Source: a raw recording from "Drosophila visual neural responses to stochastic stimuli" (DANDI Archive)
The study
The authors alter ion channel expression in single cell types of the Drosophila motion-detection circuit and ask how the timing of excitatory and inhibitory inputs to direction-selective cells relates to speed tuning. Mi1 is an excitatory input to T4, the light-edge motion detector.

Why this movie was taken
It is one of many recordings made to measure the visual responses of circuit neurons in control and manipulated flies; nobody chose it for what it shows. A living female expresses the bacterial sodium channel NaChBac in Mi1. One two-photon panel (930 nm excitation) shows Mi1 neurons in the optic lobe with GCaMP6f, brighter when calcium rises. The clip runs 0 to 59.69 s in 195 frames, each averaging 4 raw frames (about 0.31 s; times assume 13 Hz, though the series header says 3 Hz), so faster changes are blurred. It is an excerpt (raw frames 2845-3624 of 10105), already motion-corrected, smoothed by 1 px, enlarged 2x, with fixed contrast. Visual stimuli were used in the session, but what was shown during this clip is not stored. Stripes or uniform flicker are probably stray stimulus light. Scale is unknown; orientation may be rotated or mirrored.

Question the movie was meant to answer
How does calcium in NaChBac-expressing Mi1 neurons vary over time during a visual stimulation session, and where in the imaged cells?

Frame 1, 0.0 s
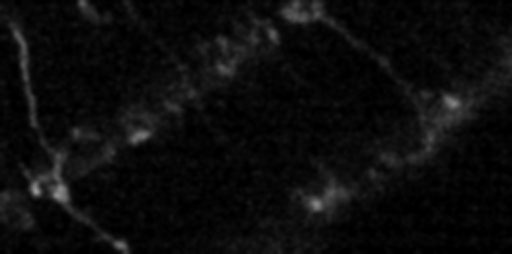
We are looking at Mi1 neurons, columnar cells of the fly medulla. From earlier work, each Mi1 sends one neurite down its column and arborises at discrete depths, mainly layers M1, M5 and M9/10. L1 releases less glutamate when light increases, which helps relieve Mi1 of inhibition, with GABA pathways also contributing (PMC6845231); Mi1 then depolarises, largely in graded fashion, and excites T4 dendrites in M10 with acetylcholine. Here Mi1 also carries NaChBac, a voltage-gated sodium channel that inactivates slowly. It often gives long, plateau-like depolarisations, yet in fly Kenyon cells it lowered spiking and odour-evoked calcium (PMC12487611), so its effect on Mi1 cannot be assumed. GCaMP6f reports voltage only indirectly and frame averaging blurs fast events.

The optical section cuts two roughly parallel bands of arbor, probably two medulla layers, with thin neurites crossing the dark neuropil beside and between them; which layers these are cannot be settled here. Most arbor is dim, suggesting low calcium at this moment, while compact varicosities are brighter, including one in the right-hand arbor and a pair where a neurite meets the other band. These spots may hold more calcium, or simply more indicator or more membrane in focus. One frame cannot separate these possibilities, nor reveal whether a stimulus is acting, so this serves as the reference state.

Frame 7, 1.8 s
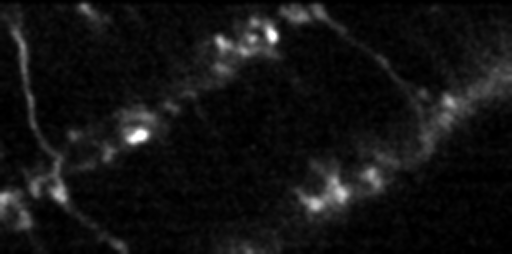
The Mi1 cells fire calcium transients in separate groups, not as one sheet. By 0.6 s, arbor clusters in both bands brighten together, then fade by 1.2 s. Meanwhile the thin neurite linking the bands brightens along with arbor at both ends, peaking around 0.9-1.2 s. At 1.5 s a terminal in the right-hand band lights up alone among its neighbours, with a weaker spot in the other band. By 1.8 s the first clusters are bright again and that terminal remains active.

Paired activity across bands fits single Mi1 neurons arborising in two layers, with neighbouring columns receiving different input. Staggered timing with stable shapes argues against a focus shift or stray light. The bright varicosities noted earlier therefore reflect calcium at least in part. The rise takes about one frame and the fall two, partly set by GCaMP6f. Local contrast changes through L1 probably drive this; NaChBac may amplify it, but spontaneous regenerative events remain possible without a stimulus record or control.

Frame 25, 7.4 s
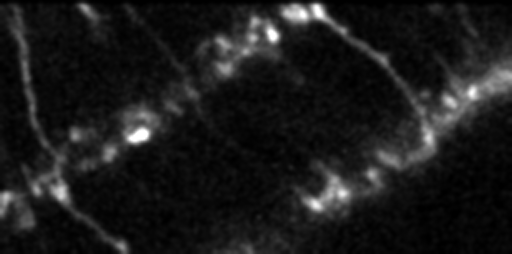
Most of the Mi1 cells enter a longer active state together, with faster, cell-specific transients on top. The neurite linking the two bands is dim at 2.8 s. By 3.7 s it has brightened along its whole length, together with the varicosities at one end and the bent arbor at the other, and it stays at about three to four times its opening level through 7.4 s. The cluster, the terminals and the arbor beyond the bend are also raised on average over this period. They fluctuate more: the other long neurite and its junction peak at 4.6 s, fall by 5.5 s and partly recover, while the arbor beyond the bend peaks at 5.8 s, drops sharply at 7.1 s and rebounds at 7.4 s.

Calcium rising together in neurite and both arbors suggests depolarisation spreading through the whole linking cell, strengthening the single-neuron reading. A state shared by many columns suggests common drive, probably a change in the visual input; slow NaChBac inactivation could prolong it. The separate dips suggest that each column also receives its own local signal. Faint neurites come into view, but the two long neurites do not broaden, so a focus change is probably small.

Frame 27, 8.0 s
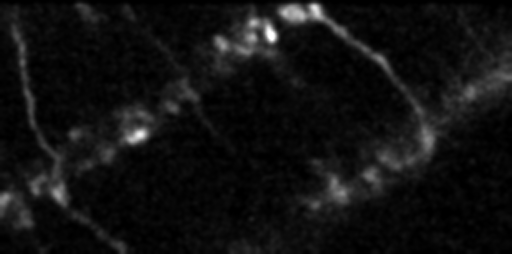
Calcium is now falling in most of the Mi1 arbors, so the active state seen up to 7.4 s is ending. The arbor beyond the bend drops first and furthest: its two varicosities dim by 7.7 s, and one is nearly lost by 8.0 s. The terminal cluster in the same band and several varicosities in the other band also fade. The linking neurite and the varicosities at its far end are still bright at 7.7 s and only begin to weaken at 8.0 s, as does its bent arbor.

Probably many of these cells are repolarising, as inhibition from L1 returns or NaChBac inactivates and potassium current takes over, while pumps clear calcium. A fall over a few tenths of a second suits GCaMP6f decay. Both long neurites slip slightly sideways between these frames but do not broaden, so the tissue moves a little without clear sign of leaving the focal plane. The later fall in the linking cell therefore probably reflects calcium staying high there longer, either because its input lasts longer or because its depolarisation does.

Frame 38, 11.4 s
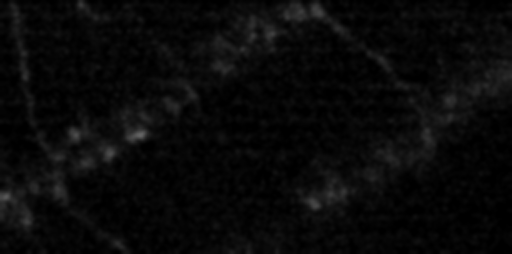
The Mi1 cells settle into a shared low, broken by brief transients in one cell after another. The linking cell ends its long active state by 8.6 s, dimming along its neurite, at its far varicosities and in its bend. The cluster and the inner terminals flicker up together at 9.8 s and fade by 10.8 s, while the outermost terminal spot is brightest at 9.5 s. The swellings beyond the bend light up sharply at 10.2 s with the linking cell still dim, and the other long neurite and its junction peak at 10.5 s. The brightest varicosity stays high until 10.8 s, then drops with nearly everything else by 11.4 s.

A low lasting about three seconds across many columns suggests that a common excitatory drive has ended, perhaps as L1 inhibition returns, leaving calcium to be cleared. The separate transients show that individual columns can still be excited. The bend seems to change outline because its own calcium is low while the swellings next to it flash; the linking neurite is dim at 11.4 s but no broader. This supports my earlier reading of the arbor beyond the bend as separately timed activity.

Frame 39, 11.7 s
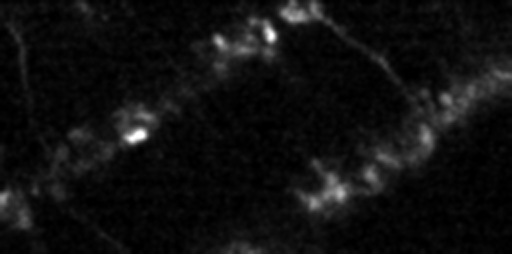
Several Mi1 cells leave the shared low within one frame while another stays quiet, so calcium rises column by column. The upper cluster, the inner and outer terminals of the right-hand band, the swellings beyond the bend and the brightest varicosity all brighten between 11.4 and 11.7 s; the far varicosities and bend of the linking cell rise too, its neurite less. The other long neurite and its junction, already low at 11.4 s, remain at their minimum.

These are the same patches of arbor that brightened in pairs across the two bands at 0.6 and 1.8 s, which fits single Mi1 neurons recruited as units. The probable cause is calcium entry as L1 inhibition is locally released, perhaps boosted by NaChBac, within about 0.3 s. The tissue also slips sideways by a small amount, since both long neurites move together, but neither broadens. A change of focal plane is therefore not needed to explain why some structures appear while the other long neurite stays dim. The common low at 11.4 s can still be read as low calcium in most cells.

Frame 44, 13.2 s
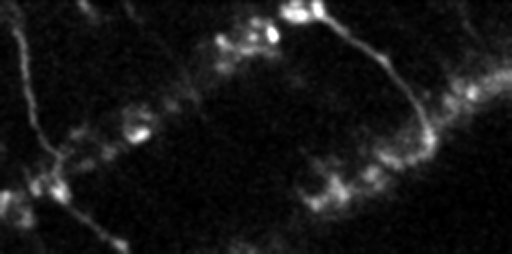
Two Mi1 neurons first rise out of step, then become bright together. At 12.0-12.3 s the other long neurite and the varicosities at its junction stand out, while the linking neurite and its bent arbor are dim. By 12.6 s the linking neurite, its bend and its far varicosities have brightened together as the other cell fades. Both ease at 12.9 s, then rise again at 13.2 s with the cluster and many terminals.

This alternation is good evidence for calcium in separate cells. Each neurite brightens along its whole length with its own varicosities, and neither changes in thickness when the other takes over, as a change of focus would tend to make it do. Staggered local input through L1 probably sets the order, with the voltage change spreading along each neurite. The shared rise at 13.2 s then suggests common visual drive recruiting several columns; regenerative NaChBac events remain possible. The brightest varicosity loses about half of its 11.7 s peak by 12.0 s, fast but compatible with a brief calcium transient seen through GCaMP6f.

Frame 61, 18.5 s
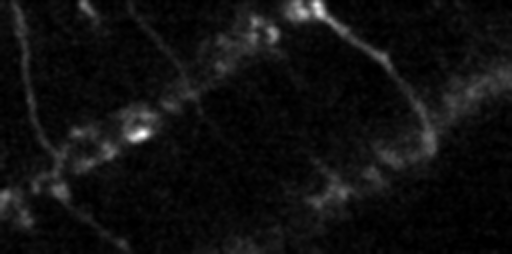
The Mi1 cells hold a second long, broadly shared active state of about five seconds, then fall abruptly. The linking neurite, its far varicosities and its bend stay raised from 13.2 to 18.2 s, dipping only partly around 16.0 s. The other cells average high as well but flicker: the other long neurite drops to about half its usual level at 13.8 s, recovers at 14.2 s and peaks again at 15.7 and 16.9 s, while the cluster and inner terminals peak together at 14.2 and 16.6 s. Common visual drive, relayed through L1, could keep these columns excited; the flicker suggests local input on top. NaChBac may prolong each depolarisation, though the movie cannot separate its share.

The end is quick: most arbors lose much of their signal between 18.2 and 18.5 s, and the linking neurite keeps its course and thickness as it dims. This fits cells repolarising together while calcium is cleared. The brightest varicosity is still bright at 18.5 s, so the fall is not uniform. The state resembles that from about 3 to 8 s in length and breadth, and its onset came about ten seconds after the earlier one.

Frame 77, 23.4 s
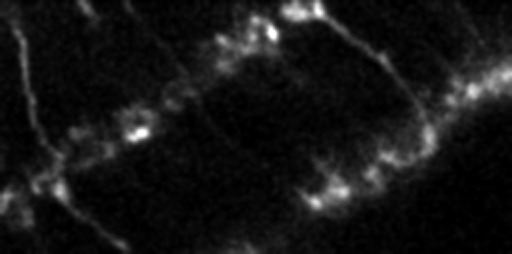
The Mi1 cells pass through a low of about four seconds, broken by separate transients, into a third broad rise. After nearly everything dims at 19.4 s, the other long neurite, its junction varicosities and the bouton and outer arbor beyond the bend brighten at 20.0 s, while the linking neurite, the cluster and the terminals stay dim. At 20.3 s the terminals and cluster flash instead; the inner terminals and cluster do so again at 21.2 s, and the outermost terminal spot at 22.5 s. From 22.8 s the rise becomes general, and by 23.4 s the cluster, linking neurite, bend and arbor beyond it are all raised.

The broad rises have now begun near 3, 13 and 23 s, so a rhythm of about ten seconds is emerging. Other recordings from this dataset, including two control flies without NaChBac, cycle with the same period. The shared component is therefore probably set by the timing of the visual stimulus, relayed through L1, and does not need NaChBac. The separate flashes fit local contrast reaching different columns. The bend stays part of the linking cell throughout, dim when that cell is quiet.

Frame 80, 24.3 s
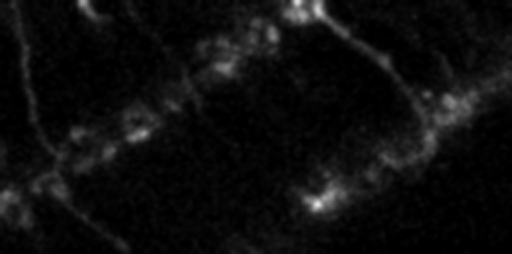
Calcium falls in many Mi1 cells but not everywhere at once. The brightest varicosity and the other long neurite with its junction swellings are dimmer by 24.3 s, and the bend fades over about 0.9 s while roughly keeping its outline. That pace fits repolarisation, with calcium clearance and GCaMP6f decay setting the fall. The linking neurite and its far varicosities hold up to 24.0 s and then weaken. By contrast, the outermost spot of the right-hand terminal cluster stays bright as the inner terminals fade from 23.7 s, and the upper cluster's main boutons fade with those inner terminals.

These pairings suggest two neighbouring Mi1 cells, one supplying the inner terminals and the main boutons of the upper cluster, the other the outermost spot and the cluster's lower edge. One has lost its drive while the other remains depolarised, through separate columnar input or perhaps a slower NaChBac-assisted decay. Beyond the bend the single bouton dims by 24.3 s while the set of swellings beside it brightens, which again fits two cells with different timing better than one arbor moving through the focal plane.

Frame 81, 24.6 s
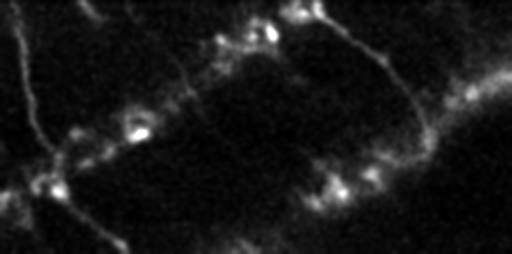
Calcium jumps in several Mi1 cells while a neighbouring one declines, so the balance of activity between columns reverses within a frame. The inner terminals and the main boutons of the upper cluster brighten together, roughly threefold, as the outermost terminal spot and the cluster's lower edge lose their lead. This is one cell taking over from the next, each with arbor in both bands, as seen when they lit up separately at 0.6 and 1.5 s. Beyond the bend, the bouton and the broad stretch of arbor farther out brighten strongly while the set of swellings eases, again two cells changing in opposite directions.

The other long neurite keeps its course and more than doubles in brightness along with its junction swelling, and the brightest varicosity follows. The linking cell rises only slightly. A new depolarisation of several columns, visually driven and perhaps NaChBac-assisted, explains this best. A depth shift is a poor explanation, because patches in opposite bands change as matched pairs and the long neurites do not broaden. The outermost spot's brightness at 24.3 s is therefore more likely lasting calcium in its own cell than a matter of focus.

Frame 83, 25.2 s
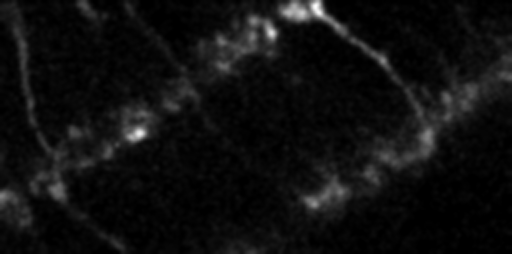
The Mi1 cells diverge, then most of them lose calcium. By 24.9 s the other long neurite, its junction swelling and the inner right-hand terminals have dimmed while keeping their outlines, as the linking neurite and its bend brighten. Opposite changes in structures that stay in place favour calcium: one cell and some terminals are probably repolarising, with pumps clearing calcium, while the linking cell depolarises briefly. This supports a calcium transient in the other long neurite at 24.6 s, driven by local input through L1 or by NaChBac.

The drop by 25.2 s extends this to most cells. The upper cluster fades together with the inner terminals, and the bouton and outer stretch beyond the bend dim while the swellings beside them brighten, the same exchange between two cells as before. The thin crossing neurite dims too, and the long neurites keep their thickness, so there is no clear sign that the section has moved in depth. The linking neurite and its far varicosities stay relatively bright, which suggests that this cell's calcium outlasts its neighbours'.

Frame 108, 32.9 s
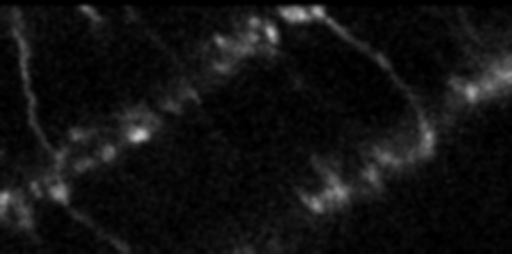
Most of the Mi1 cells complete a broad active state, fall into a deep shared low, and then recover unevenly. Calcium is raised in the arbors of both bands from 25.5 to 28.0 s, with the linking cell steadiest and the other long neurite flickering. By 28.3 s the cells are falling, and they are near their lowest at 30.5 s. The neurites keep course and thickness as they dim, so calcium clearance after repolarisation probably accounts for the fall. It comes about ten seconds after the fall near 18.5 s, in step with the shared cycle, so a timed loss of visual drive through L1 is the likeliest cause.

The low is not silent. At 29.8 s the bouton, outer stretch and swellings beyond the bend, the brightest varicosity and the cluster flash for one frame. The brightest varicosity is high again at 30.5 s when nearly everything else is dim, so it probably has some input of its own. By 31.7 s the other long neurite and its junction recover strongly, and the linking neurite briefly.

Beyond the bend, the bouton and the swellings brighten alone or together, both at 27.7 s, which fits two cells.

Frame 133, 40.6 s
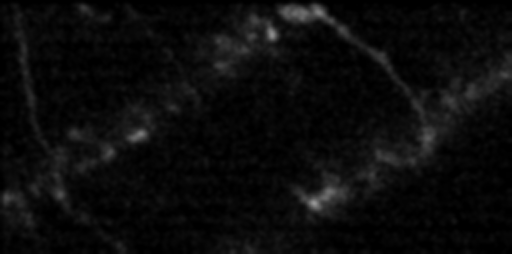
The Mi1 cells rise for a fourth time, with a brief break, and then share a low. A first rise at 33.2-33.5 s collapses at 33.8 s in most cells while the linking cell stays raised. Until 35.4 s different columns take turns: the outermost terminal spot and the swellings beyond the bend flash at 34.2 s, when the other long neurite is almost dark, and that neurite and its junction recover at 34.5 s. From 35.7 to about 38 s the activity is broad. The linking neurite and its far varicosities hold a plateau, the terminals and cluster peak together at 37.2 s, and the bouton, the swellings and the varicosities near the junction peak at 37.8 s. By 38.5-39.1 s most have fallen.

This keeps the cycle of about ten seconds, as expected if the stimulus times the shared drive. Local L1 input probably sets the order within it, and NaChBac could prolong the linking cell's plateau, though sustained input would do the same. The bouton and the swellings beyond the bend alternate or coincide, so they behave as two cells. At 40.6 s nearly all arbors are dim, with calcium probably cleared; the outermost terminal spot keeps a relatively bright tip.

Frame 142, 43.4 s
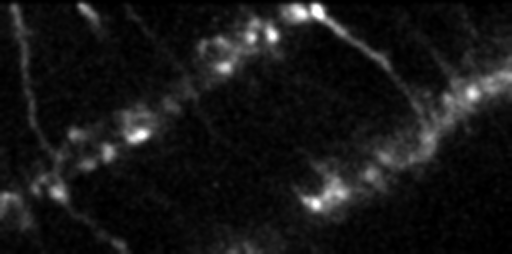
The Mi1 cells leave the shared low a few at a time, then rise together. At 40.9 s the upper cluster and inner terminals brighten with the brightest varicosity and the varicosities near the other neurite's junction, while the other long neurite itself stays dim. At 41.5 s the outermost terminal spot and the swellings beyond the bend flash, and the long neurite starts to rise. By 42.5 s those have faded, and the other long neurite, its junction and the brightest varicosity are up. By 43.1 s this group has dimmed as the bouton beyond the bend rises, with the linking cell still above its level at 42.5 s.

This succession fits separate columns each receiving local input. The bend is faint from 40.9 to 42.5 s because the linking cell's calcium is low along its whole length; the neurite does not broaden. At 43.4 s most cells brighten within about 0.3 s, with bend and bouton keeping their outlines. This fifth broad rise comes about ten seconds after the previous one, so several cells have probably been released from L1 inhibition by the same stimulus change, with NaChBac perhaps enlarging the depolarisation.

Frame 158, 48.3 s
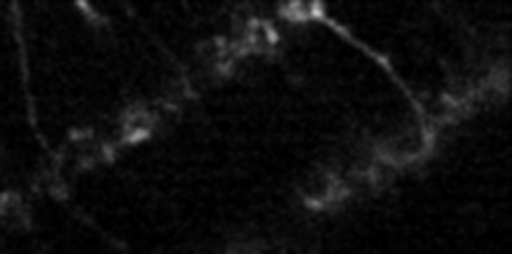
The linking Mi1 cell holds raised calcium for about 4 s while its neighbours fluctuate, then nearly all the cells fall to a shared low. From 43.4 to 47.4 s its neurite and far varicosities stay bright, strongest at 43.7 s and again around 45.8 s. Meanwhile the right-hand terminals fade by 46.8 s and partly recover, whereas the other long neurite and its junction are high at 46.5 s and weaken by 47.1 s. Sustained or repeated depolarisation would explain the linking cell's plateau; lasting visual input is likely, given the shared ten-second cycle, and slow NaChBac inactivation could add to it.

Many arbors are still bright at 48.0 s and dim together by 48.3 s, with the linking neurite and bend keeping their course and thickness. The cells have probably repolarised together, leaving pumps to clear calcium. The junction varicosities nearly vanish. The brightest varicosity still stands out, but it has lost more than half of its signal, so it shares this fall. The bouton beyond the bend persists when the linking cell dips at 46.8 s and is nearly lost at 48.3 s, as expected of a separate cell.

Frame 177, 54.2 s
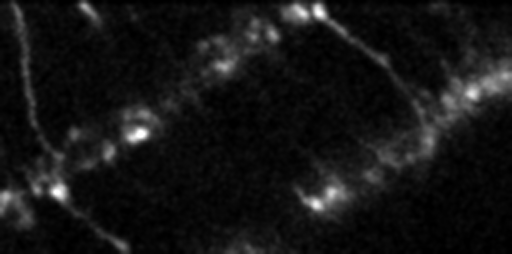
The Mi1 cells flash in groups during a low, then share a strong rise. At 48.9 s the other long neurite, its junction and nearby varicosities recover first, with a smaller rise in the linking neurite, then ease. The upper cluster and the inner right-hand terminals brighten together at 49.2 and again, more strongly, at 51.1 s, while the linking cell and its bend stay low. Such matched changes in two bands fit one cell depolarising, probably through its own columnar input. At 52.6 s the bouton and outer stretch beyond the bend, the cluster and the other long neurite flash for one frame.

Between 52.9 and 53.2 s the arbor beyond the bend brightens sharply along with the linking neurite, its far varicosities and the junction, while the cluster dims. The cluster and inner terminals then peak at 53.5 s, nearly everything but the linking cell, the cluster's lower edge and the outermost terminal dips at 53.8 s, and most cells are bright at 54.2 s. This sixth rise keeps to the cycle of about ten seconds, so common drive relayed by L1 is likely; the order within it differs between columns. NaChBac may enlarge these events, but nothing here isolates its effect.

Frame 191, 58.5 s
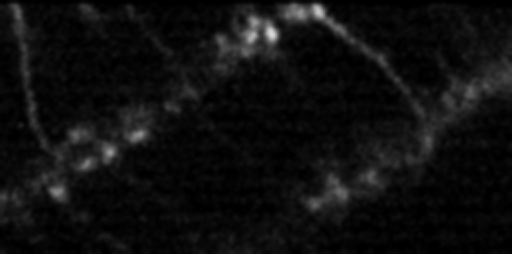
The shared active state of the Mi1 cells lasts until about 58.2 s and then ends abruptly. Within it, single cells keep their own timing. The junction of the other long neurite and the bouton beyond the bend rise and fall several times. The linking neurite with its far varicosities and bend is strongest at 55.1 and 56.0 s and stays raised to 57.2 s. The varicosities near the other junction are especially bright from 55.4 to 57.8 s, continuing a gradual increase there over the clip, which could be rising calcium or slow drift of these structures into focus.

At 58.2 s nearly all cells flash together, most strongly the upper cluster and inner terminals, which roughly double within a frame. By 58.5 s the right-hand terminals, bend and outer arbor are dim. The cluster's inner boutons remain brighter, probably because they are decaying from the highest peak. Cells depolarising and then repolarising together fits a common visual input, perhaps a change of stimulus, as the fall again comes about ten seconds after the last. NaChBac-assisted firing could enlarge the flash, but this movie cannot show that.

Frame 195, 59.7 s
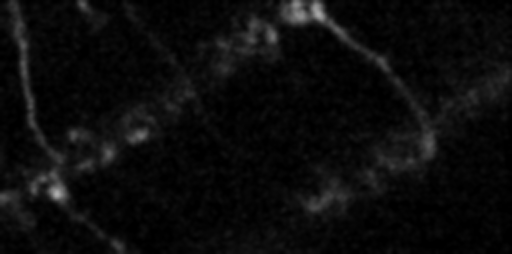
The other long Mi1 cell recovers from the low first, and the linking cell follows modestly. The low deepens at 58.8 s, when the upper cluster's inner boutons fade. By 59.1 s the other long neurite, its junction swelling and the arbor just beyond that junction have brightened, while the linking cell is still falling along its whole length. The linking neurite, bend and far varicosities strengthen at 59.4 s and then hold, as the right-hand terminals rise briefly and ease.

The junction swelling and neurite stay bright at 59.7 s while the neighbouring arbor and brightest varicosity fade, which suggests calcium changing separately in different cells. Staggered L1-relayed input could cause this, as in the earlier lows; NaChBac-assisted depolarisation is also possible. The neurite, its junction and the process that leaves it brighten as one unit. There the neurite appears to give off side branches and continue onward, as a Mi1 cell passing through one layer toward another would.

The clip thus ends with calcium uneven across cells, in the low part of the shared ten-second cycle. Without the stimulus record, the cause of each transient and NaChBac's share in it remain unknown.

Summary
Mi1 neurons carry light-increase signals through the medulla: from earlier work, falling glutamate release from L1, with GABA pathways (PMC6845231), lets Mi1 depolarise and excite T4 with acetylcholine. Here two bands of Mi1 arbor, probably two layers, and their neurites keep a stable layout while calcium changes on two time scales. A slow, shared cycle of about 10 s raises most cells for about 5 s, starting near 3, 13, 23, 33, 43 and 53-54 s and ending near 8, 18.5, 28.5, 38.5, 48.3 and 58.3 s. It carries about 57% of the variance of the mean arbor signal. Faster transients of one or two frames occur on top and differ between cells. Depolarisation probably opens calcium channels, and pumps then clear the calcium. The tissue slips slightly sideways, but the long neurites have the same thickness in highs and lows, so depth shifts explain little of this. If the true rate were 3 Hz, all durations would be about four times longer; the round 10 s period favours 13 Hz.

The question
The movie answers much of it. Over time, calcium follows the 10 s cycle with fast flicker. In space, it changes in cell-sized groups that span both bands: the linking neurite with its bend and far varicosities; the inner terminals with the upper cluster's main boutons; the outermost terminal with the cluster's lower edge; and the other long neurite with its junction and onward process. Beyond the bend, the bouton with its outer stretch and the set of swellings form two more groups. Frame-to-frame changes correlate at about 0.8-0.9 within these groups and from near zero to 0.5 between them. The apparent exchanges of boutons, as at 24.6 s, are therefore mainly different cells taking turns. The linking cell and the bouton follow the slow cycle most strongly, about twofold. Two control flies and another NaChBac fly in the dataset show the same period, while another recording of this fly shows it only weakly. Stimulus timing is thus the probable cause of the shared cycle, and NaChBac is not required. Which transients are visually evoked, and what NaChBac adds, cannot be told without the stimulus record and matched controls; elsewhere NaChBac can even lower excitability (PMC12487611).

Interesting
1. The brightest varicosity stays bright through the lows at 18.5 and 30.5 s, but falls with the others at 11.4, 40.6 and 48.3 s. It may have some input of its own and simply hold more indicator. Confidence that it differs: low to moderate; cause: low. Test with single-cell labelling, a calcium-insensitive red marker and volumetric imaging.

2. The linking cell brightens as one unit along its neurite and both arbors, with plateaus at 3-8, 13-18 and 43-47 s. Voltage may spread through the cell and open calcium channels along the neurite, perhaps regeneratively with NaChBac. Confidence in whole-cell activity: high; in regeneration: low. Test with voltage imaging or patch recording in the dark, comparing control and NaChBac Mi1, with L1 silenced.

3. Neighbouring columns share the 10 s cycle yet take turns within it, most clearly the two cells of the terminals and cluster. A common stimulus period may carry local contrast that differs between columns. Confidence in separate cells: high; in a stimulus origin: moderate. Test by repeating known stimuli and a blank screen, and aligning each cell's calcium to its own receptive field.

